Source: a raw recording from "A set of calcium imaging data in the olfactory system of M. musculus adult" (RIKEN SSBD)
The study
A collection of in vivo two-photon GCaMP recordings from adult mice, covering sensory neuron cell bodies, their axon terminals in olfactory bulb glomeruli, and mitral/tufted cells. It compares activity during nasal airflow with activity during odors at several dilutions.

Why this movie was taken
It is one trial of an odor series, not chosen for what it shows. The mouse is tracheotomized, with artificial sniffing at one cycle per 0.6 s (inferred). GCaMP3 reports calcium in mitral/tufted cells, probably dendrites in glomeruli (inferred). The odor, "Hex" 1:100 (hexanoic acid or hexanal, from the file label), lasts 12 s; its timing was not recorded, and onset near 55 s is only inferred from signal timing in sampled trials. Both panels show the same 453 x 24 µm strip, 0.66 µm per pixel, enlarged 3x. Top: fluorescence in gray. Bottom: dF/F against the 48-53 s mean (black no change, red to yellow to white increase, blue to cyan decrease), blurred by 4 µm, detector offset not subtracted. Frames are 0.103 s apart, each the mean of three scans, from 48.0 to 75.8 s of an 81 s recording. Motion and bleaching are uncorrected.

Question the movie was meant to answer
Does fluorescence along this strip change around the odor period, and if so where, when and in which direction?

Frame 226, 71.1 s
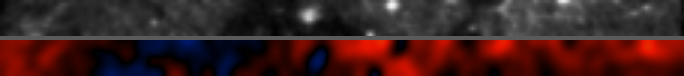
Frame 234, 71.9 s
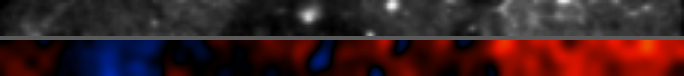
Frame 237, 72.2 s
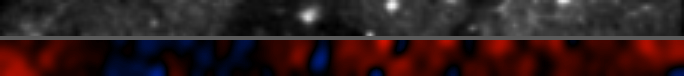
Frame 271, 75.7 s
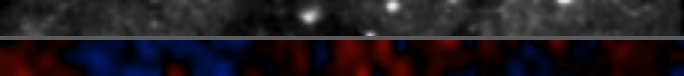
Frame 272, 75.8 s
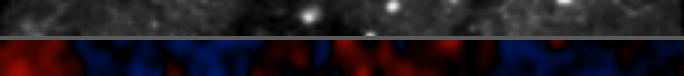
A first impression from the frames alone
The sniff-phase reversal outlasts the calcium response. Seen: the two ends pulse in step before odor (both up at 49.5 and 51.9 s, both down at 48.0 s). Late in the record they oppose each other: at 74.2 and 75.8 s the textured neuropil is below baseline while the extreme opposite end is above it. By then the textured neuropil has returned to its pre-odor mean and its swings to about pre-odor size. Inference: the odor leaves a change in timing after the change in level has gone. It could be residual odor too weak to raise the mean, altered inhibition or short-term plasticity, or sensory neurons whose mechanical response is still adapted. A rate-based dF/F measure would call this circuit recovered.

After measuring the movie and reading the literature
Sniff rhythm stays reversed as odor response fades
In one strongly odor-driven part of a mouse olfactory bulb, the small calcium pulse that follows each sniff shifts to nearly the opposite timing during odor and stays shifted for all 24 late sniff cycles measured in four trials, but average calcium had clearly fallen to its pre-odor level or below in only one trial, and lingering odor could explain it.

The tests that would separate a lasting circuit change from leftover odor, namely a blank-valve trial, measured odor and the last 5 s of recording, could not be run. The available test of 'outlasts the calcium response' goes partly against it: in this movie none of six late cycles has a mean at or below baseline, and over four movies 8 of 24 do, or 6 of 24 (one movie) after a drift reference.

The reversal itself is solid. Mitral and tufted cell dendrites pulse with each sniff even without odor. Before odor, the textured neuropil is in step with the opposite patch at a 0.600 s rhythm, and within about 30 degrees of the extreme end. During odor its pulse slides steadily later, and from about 68 s it holds at 140-150 degrees. Late cycles are reversed in 24 of 24 across four trials, against 0 of 44 before odor, with either reference. Every trial starts in step, so the state resets between trials if the files are successive trials.

Ordinary artefacts do not explain it. The phase map is uniform across the territory with a sharp edge, and the result survives motion correction and background subtraction. An in-step trace placed on the real decay is recovered in step. Three-scan averaging keeps nearly six samples per cycle and cannot reverse one region against another. Some of the extreme end's positive color is a standing offset.

The cause is untested. Reversed amplitude and mean fade together, and the fitted mean is still heading below baseline in all four trials, so this looks like the tail of an odor response. An intact airflow rhythm under a decaying late component fits better in three of four trials, but clearly in only one; FOV1_10 prefers decay to zero. Other measurements go against a simple tail: a freely fitted leftover rhythm is never in step, though poorly constrained; the reversed rhythm extrapolates to 0.06-0.12 at zero mean in all four; and the middle region loses its odor rhythm by about 70 s. I favour a slow odor tail (about 55%) over altered inhibition or plasticity (28%) or adapted airflow input (12%). The claim covers one territory in one field with one odor.

The record has no paper text, and the likely source, Iwata et al. 2017, could not be opened; its title concerns phase coding of odor. The nearest paper opened, PMC8059884, reports glutamate input returning slowly to baseline after odor. Left as new is the reversed sniff phase in such a tail. A paper titled for an 'odor afterimage' could not be read.

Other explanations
(a) Altered inhibition or short-term plasticity, so that each sniff evokes a dip (about 28%). For: FOV1_10 is at or below baseline in 6 of 6 late cycles and reversed in all 6; freely fitted leftover rhythm is not in step. Against: the reversed amplitude keeps fading and in FOV1_10 nears zero (0.020 at the end); the undershoot is confounded by drift and bleaching. (b) Sensory airflow response still adapted, plus a residual component (about 12%). For: patch amplitude roughly halves (0.119 to 0.064, FOV1_7); decay to zero fits FOV1_10 best. Against: the extreme end keeps its amplitude (0.125 to 0.154). (c) Motion, contamination, detrending, averaging or display artefact (under 3%): fails checks. (d) References moved instead (under 2%): on a fixed 0.600 s clock the patch moves about 15-20 deg and the end about 50 deg, the textured neuropil about 130 deg.

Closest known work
Nearest OPENED: PMC8059884: glutamate input to mitral/tufted cells can show prolonged increases that return slowly to baseline after odor offset, and facilitating rises (e.g. hexanoic acid). Same: slow odor tail at the same cells' dendrites. Different: no sniff phase after offset in the passages read. Left as new: the sniff-phase reversal in that tail, and in 1-2 of 4 movies its presence at or below baseline level. PMC7378796 (opened): preferred sniff phase of sensory and mitral/tufted neurons; no match for 'after odor'. PMC4672005 (opened): latency and amplitude across concentration and adaptation; no post-offset phase in passages read. PMC3432043 (opened) and PMC12236928 (opened): no match for the offset terms searched. NOT opened: Iwata et al. 2017 (no PMC id found), probably the nearest overall; Patterson et al. 2013, PMC3761593 (unreadable; title in a check: odor representations 'persist as an odor afterimage').

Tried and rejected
Could not be run: blank-valve trial, odor and airflow measurement, last 5 s, raw unaveraged data. Came out against the strong claim: late mean at or below baseline in only 8 of 24 cycles, 6 of 24 after drift reference. Rejected artefacts: motion and neuropil contamination, detrending, short-window noise (pre-odor 1.9 s windows -28 to +5 deg; single cycles 0 of 44 reversed). Undecided: whether the rhythm heads to zero or to its old in-step vector. First registration script failed on a library argument, redone in a check.

